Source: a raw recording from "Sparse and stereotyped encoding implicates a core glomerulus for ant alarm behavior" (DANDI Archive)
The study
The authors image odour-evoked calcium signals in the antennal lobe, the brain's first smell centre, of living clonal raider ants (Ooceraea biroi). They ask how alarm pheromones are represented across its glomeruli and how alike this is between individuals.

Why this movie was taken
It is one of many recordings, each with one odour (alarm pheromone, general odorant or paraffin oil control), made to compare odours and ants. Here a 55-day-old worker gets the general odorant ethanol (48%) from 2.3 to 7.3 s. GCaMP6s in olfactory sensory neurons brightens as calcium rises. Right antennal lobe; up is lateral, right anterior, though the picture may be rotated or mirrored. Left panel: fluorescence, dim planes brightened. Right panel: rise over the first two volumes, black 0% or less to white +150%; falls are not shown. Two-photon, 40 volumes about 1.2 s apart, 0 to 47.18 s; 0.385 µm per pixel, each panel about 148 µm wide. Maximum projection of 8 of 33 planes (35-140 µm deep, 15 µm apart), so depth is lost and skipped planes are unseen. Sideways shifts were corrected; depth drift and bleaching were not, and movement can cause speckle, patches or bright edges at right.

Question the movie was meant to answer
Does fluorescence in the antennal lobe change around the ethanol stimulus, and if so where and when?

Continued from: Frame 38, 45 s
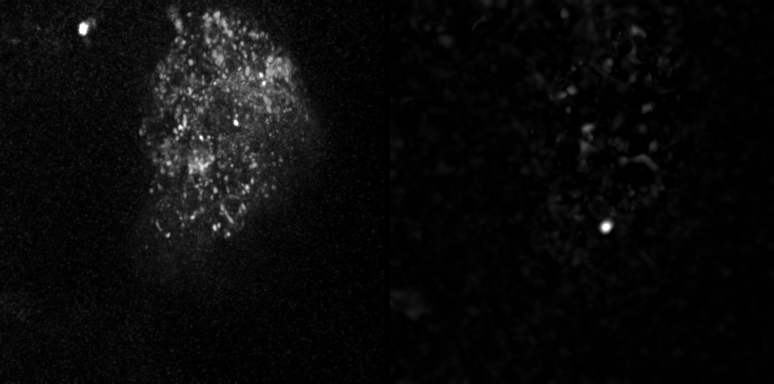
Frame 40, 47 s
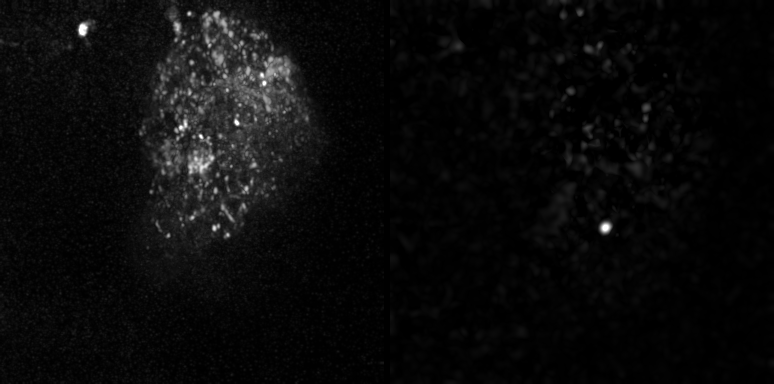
About 40 s after ethanol ends, the sensory axon terminals again show only brief, scattered apparent rises. The curved band is gone by 46 s, replaced by a coarser set of mid-lobe patches and a short chain of spots, and these shrink to dim fragments by 47 s. The band was therefore not the rim of a steadily active glomerulus. Puncta in the anterolateral lobe and the denser mid-lobe patch stand out more in the fluorescence without a matching filled rise, so shifting varicosities remain the likelier cause.

The medial spot stays round and bright in both volumes, at about three and a half times its resting fluorescence, although the map's ceiling would hide a further rise. By 47 s the fibres around it match their resting outline, so lasting calcium in one axon fits better than general displacement.

Across the recording, I find one probable response timed to ethanol: the posterolateral chain, which rose during the pulse, lost more than half of its rise by 13 s and was back at its resting level by 24 s. The same place behaved similarly in this ant's second ethanol recording. An odour-triggered movement repeated in both trials is not excluded, and weak, inhibitory or unsampled responses could have been missed.

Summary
Olfactory sensory axons carry odour information from the antenna into the lobe's glomeruli, where spikes admit calcium and brighten GCaMP6s. At 0 s the axons show only resting fluorescence, in fine puncta and fibres. During ethanol (2.3-7.3 s), scattered weak rises appear by 4 s. A posterolateral chain of terminals then brightens steadily, by about 19% at 5 s and 34% at 7 s. It stays about a third above rest until 12 s, drops to about 13% at 13 s and is back to rest by 24 s. Mid-lobe spots appear at 7-8 s, peak near 12 s, dip at 19 and 22 s and fade by about 28 s. Weak, widespread webs come and go at 19, 22, 30, 34, 38 and 44 s. In most of these volumes the axon anatomy also departs from its resting outline and then returns, so intermittent movement, rather than steady drift or bleaching, probably explains the webs. One medial spot, present from 36 s, stays bright to the end.

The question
Fluorescence does change around the stimulus. Lobe-wide, strong glomerular activation is not seen. The best-supported change is the posterolateral chain, which probably reports ethanol-driven calcium in one or a few glomeruli. It rises during the odour, it is already strong at 7 s when the rest of the lobe lies near its resting outline, and the matching place in a second ethanol recording from the same ant rises with the same timing and similar size. Related work on this ant treats a mean peak of at least 20% as a glomerular response and finds that ethanol activates glomeruli (PMC11265976), though its measure is not identical to mine. The mid-lobe spots do not repeat in the second recording, so I would not call them ethanol responses. Later rises, such as those at 23, 34 and 47 s, are too late to be ordinary responses. I had no paraffin oil control, an odour-triggered movement could repeat across trials, and weak, inhibitory or unsampled responses remain possible.

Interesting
1. The posterolateral chain outlasts the pulse by about 5 s here but begins to fall about two volumes sooner in the second ethanol recording. Lingering odour or slow calcium clearance could vary between trials, or depth shifts could alter its apparent duration. Confidence in a real response is moderate. Repeated ethanol and paraffin oil trials with continuous depth sampling and a calcium-insensitive second label would test it.

2. The medial spot, about 4 µm across, brightens from 36 s to about three and a half times its resting fluorescence. It dims when nearby fibres are displaced at 40 and 44 s, and it is bright when they match rest at 42 and 47 s. That favours sustained calcium in one axon over a general depth shift, but a swelling moving on its own is possible. The same second label would separate them.

3. The mid-lobe spots dip at 19 and 22 s, when the lobe is displaced, yet the two lateral ones stay bright at 17-18 s, when it is near rest. Movement probably causes the dips, while lasting calcium in a few axons could underlie the plateau. Fast single-plane imaging with depth tracking, before and after silencing the antenna, would test this.

